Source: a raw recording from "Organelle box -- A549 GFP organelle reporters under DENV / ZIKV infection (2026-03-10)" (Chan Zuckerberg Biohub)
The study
Live human lung adenocarcinoma cells (A549), each well carrying one GFP-tagged organelle marker, were imaged in 3D every 6 h on a spinning-disk confocal, in two uninfected wells, one Dengue-virus well and one Zika-virus well.

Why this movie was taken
It is one of 16 fields from the Dengue well (C2) for the chromatin marker, part of a collection allowing organelles to be compared with and without infection; it was not chosen for what it shows. Left: GFP-tagged H2BC21 (chromatin), a maximum projection that may not span the cells' whole depth, shown with gamma 0.7; the brightest parts can saturate. Right: label-free phase of the same field, one plane, reconstructed from brightfield. 0.353 µm per pixel. Only 3 frames, at 0, 6 and 12 h after the first; filming began a few hours after virus was added (exact delay and dose not given). Later frames were cut because no cells were in focus. No channel reports which cells are infected. Cells can move, divide or detach unseen between frames. Bleaching, drift and focus are not corrected.

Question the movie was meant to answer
In a well given Dengue virus, do the number, position, shape or chromatin pattern of nuclei, and the cells' appearance in phase, change over 12 h, and if so how?

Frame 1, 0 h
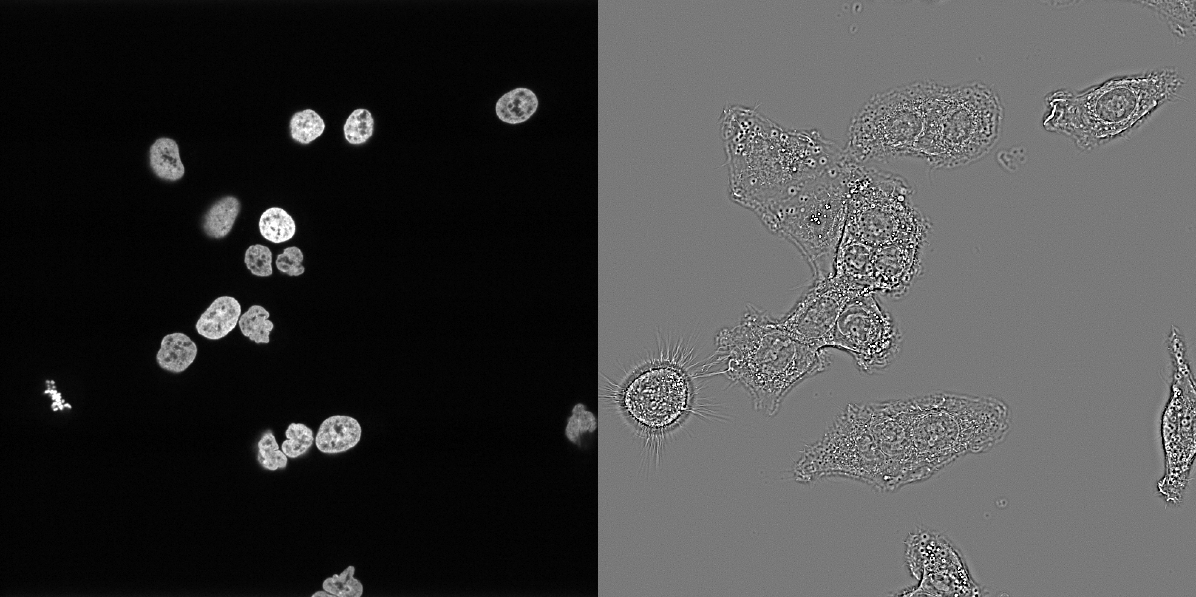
These are A549 lung epithelial cells, whose H2BC21-GFP is built into nucleosomes, so its signal reports where DNA is and how tightly it is packed. In interphase, chromatin fills the nucleus except for domains such as nucleoli; in mitosis it condenses into chromosomes. Dengue is an RNA virus that, from other work, replicates on ER membranes in the cytoplasm, although its capsid protein can enter nuclei and bind histones. Any nuclear change here could therefore be direct or secondary to cell stress, and nothing marks which cells are infected.

The population is sparse, attached and still cycling. About sixteen nuclei are in interphase, with finely textured chromatin interrupted by dark holes, the larger ones probably nucleoli. One cell is in mitosis: it has rounded up, remains tethered by radiating retraction fibres, and holds its chromosomes in a compact, intensely labelled, irregular bar, consistent with late prometaphase or metaphase. The other cells are spread, alone or in small islands, some with vesicle-like granules in their cytoplasm.

Several nuclei are deeply notched or lobed. Aneuploid A549 cells often have irregular nuclei, probably from earlier division errors or a weak lamina, so this early shape is not evidence of infection. Brightness differences between nuclei probably reflect reporter expression, compaction and depth.

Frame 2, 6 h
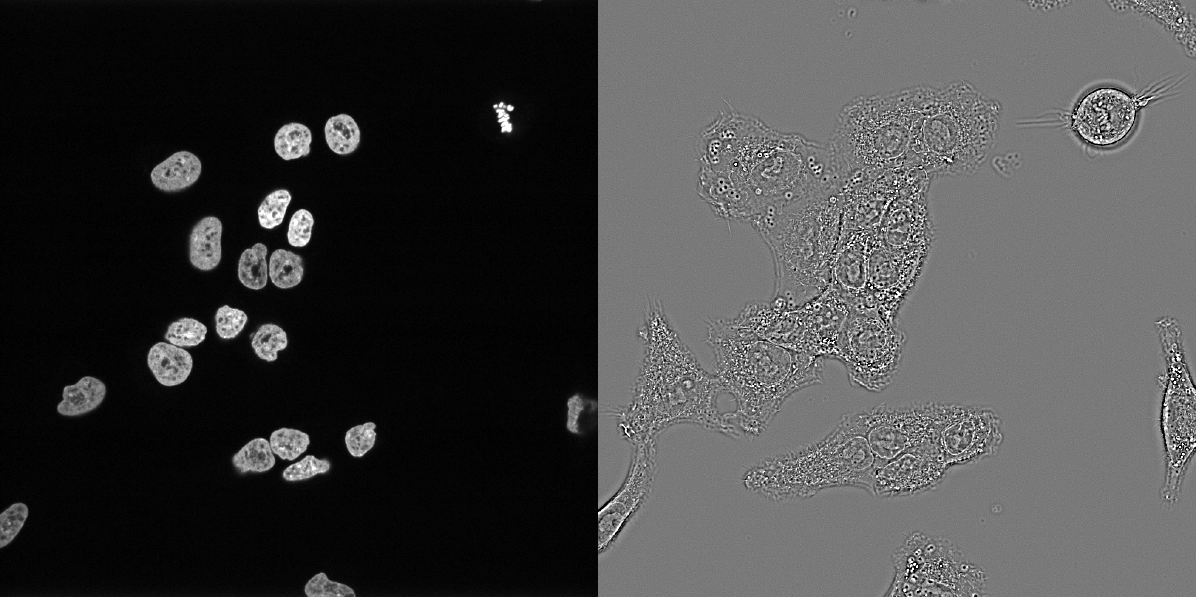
The population kept cycling: chromosome sets were duplicated and separated, and nuclei rose from about 17 to 21, counting mitotic cells as one and leaving out a sliver of a further nucleus that was visible only at 0 h, at the field's edge. The divisions fell between frames, but the strongly labelled nucleus in the upper part of the main island and the large one below it are each replaced by two smaller nuclei of similar brightness, as is probably the largest nucleus of the lower island. The earlier mitotic cell has gone, and two flattened cells near its site, both with weak chromatin label, are probably its daughters, though one could have migrated in. Four divisions roughly fit the mean of about 21 h between A549 divisions measured elsewhere (PMC4964947).

The isolated spread cell has now entered mitosis, condensing its chromosomes into an irregular plate and rounding up, with retraction fibres along its former long axis.

The interphase cells are also growing. The traceable undivided nuclei all enlarged, typically by about 30%, and most show larger chromatin-poor spaces, probably nucleoli; growth and flattening could both contribute, and focus may exaggerate it where nuclei were blurred at 0 h. Cells spread and the gap between the upper pair and the main island closed. Lobing persists without obvious fragmentation or pyknosis, so there is no clear sign of virus-induced death or cycle arrest, although the dividing cells may be uninfected.

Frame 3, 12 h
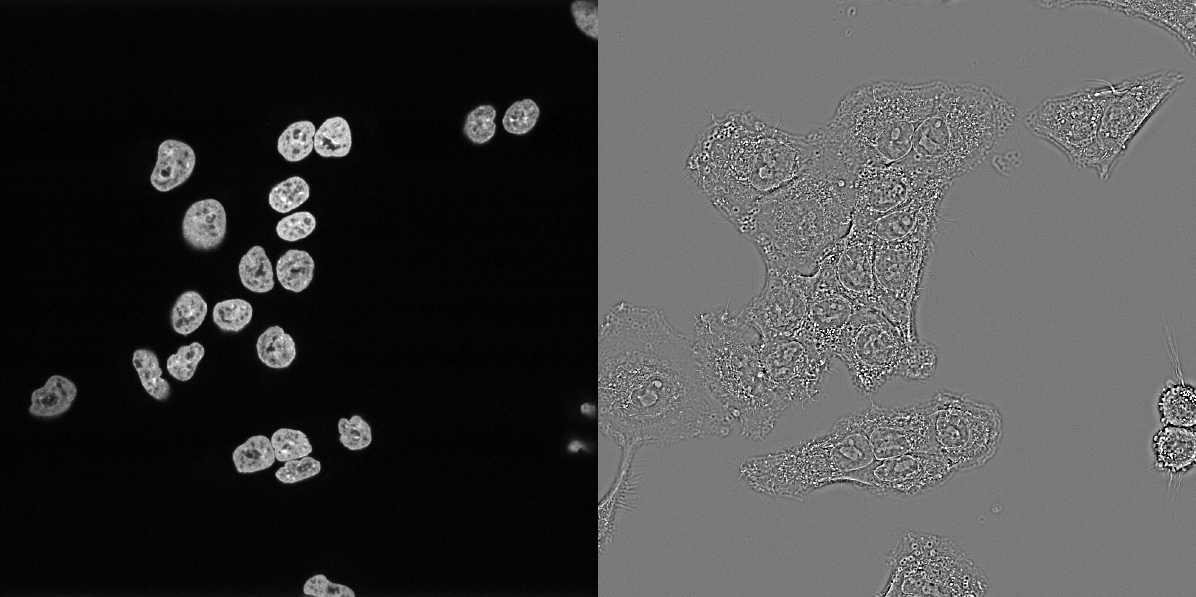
The population is still completing divisions. The cell in mitosis at 6 h has segregated its chromosomes, and its two respread daughters have similar interphase nuclei, which implies that its spindle checkpoint was satisfied. The large nucleus at the lower left of the main island is replaced by two smaller ones, most likely its daughters. At the field's edge, the spindle-shaped cell has become two rounded, blebbing, touching cells, each with compact chromatin, probably in telophase or cytokinesis, though the edge cuts them off and their chromatin is partly out of focus. The count rises from 21 to about 24, matching three divisions; one nucleus leaving the field and another entering cancel out.

The daughters that formed before 6 h now look like nuclei rebuilding in G1. All six in the islands expanded, by about 7-30%, and their largest chromatin-poor space, probably a nucleolus, widened from about 2-3 to 5-14 µm², while their summed H2BC21 signal stayed nearly level. The undivided nuclei instead gained about 20% in summed signal, as expected if many are replicating DNA and adding histones, although a maximum projection measures this only roughly.

The newest island daughters are lobed, supporting an origin in division or nuclear reassembly, while some older notches have softened. No pyknosis, fragmentation or cell loss is clear. Over 12 h there is growth but no recognisable dengue effect. Infection may be too early or too rare to show, and without an infection marker subtler changes cannot be excluded.

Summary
A549 cells grow as loose epithelial islands, and H2BC21-GFP in their nucleosomes reports how DNA is packed and shared out at division. At 0 h about 17 cells were present, besides a sliver of one more at the edge. One was rounded on retraction fibres with condensed chromosomes, and the rest were in interphase. By 6 h three large nuclei appeared to have been replaced by pairs, two flattened cells had probably come from the first mitotic cell, and another cell had entered mitosis, making about 21. By 12 h that cell had become two respread daughters, another island nucleus had apparently divided, and the edge cell was finishing division, making about 24. Seven divisions in 12 h imply a doubling time near 24 h, close to the 21 h between A549 divisions measured elsewhere (PMC4964947), although the sample is small. Between divisions nuclei grew: those that did not divide enlarged by about a third to nearly twofold over 12 h, and new daughters expanded as their probable nucleoli widened. Lobes softened in some nuclei and appeared in others, and no cell visibly died.

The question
The movie answers it partly. Number changed clearly, from about 17 to 21 to 24 across 0, 6 and 12 h, most likely through division. Position changed modestly: nuclei shifted within islands, the upper pair drew together, and gaps between islands closed. Shape varied from cell to cell, with daughter nuclei smaller than their parents, nearly all nuclei then enlarging, and lobes changing in both directions. Chromatin changed most with mitosis; between mitoses its dark, probably nucleolar spaces became fewer-grained and larger in most nuclei. In phase, cells rounded, divided and respread, and cell cover rose from about 30% to 40% of the field, without widespread shrinkage or detachment.

None of this is specific to dengue. In three uninfected fields of the same experiment nuclei also increased over 12 h (by roughly 25-60%, including cells crossing the edges), mitotic cells were present, lobed nuclei occurred, and cell cover grew by a similar proportion (25-33%, against about 31% here). Two other dengue fields also gained nuclei. Three early frames and no infection marker mean the movie cannot separate absence of an effect from absence of infection, or exclude subtle effects. In other work on A549 cells, dengue had lowered many cell-cycle proteins and lamin B1 by 28 h (PMC3966871), so nuclear effects might appear only later.

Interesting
1. Division may follow the mother's adhesion pattern. The isolated cell rounded with polar retraction fibres and its plate across them (6 h). Its daughters lay along that axis in much of the old footprint (12 h). The edge pair also aligned with its mother's long axis. In other cells, retraction fibres guide spindles and respreading, and oncogenic Ras can sever them (PMC7614879). Moderately confident, with only two cases. Test: image every few minutes on micropatterns, or cut fibres by laser.

2. Nuclear signal may separate cycle phases. From 6 to 12 h, undivided nuclei gained about 20% in summed H2BC21 signal, while six new daughters stayed nearly level although they expanded, as expected for S phase against G1. A maximum projection is not a true total, and focus could contribute. Low to moderate confidence. Test: sum full stacks with a replication marker.

3. Lobing may be reversible. One deeply lobed island nucleus rounded over 12 h, while another in the upper-left cell was notched, smoother, then notched again. Lamina weakness or cytoskeletal force could explain this, but so could rotation or focus. Low to moderate confidence. Test: 3D imaging with lamin labelling and actin or microtubule inhibitors.

4. Ring-like granules in the upper-left cells, scattered and conspicuous at 0 h, lie mostly in clusters near the cell margin at 12 h. Whether they became fewer is unclear, because the apparent fall depends on how strongly contrasted a granule must be. They could be lipid droplets, lamellar bodies or endosomes. Low confidence. Test: lipid and lysosome dyes with viral antigen staining, in infected and uninfected wells.

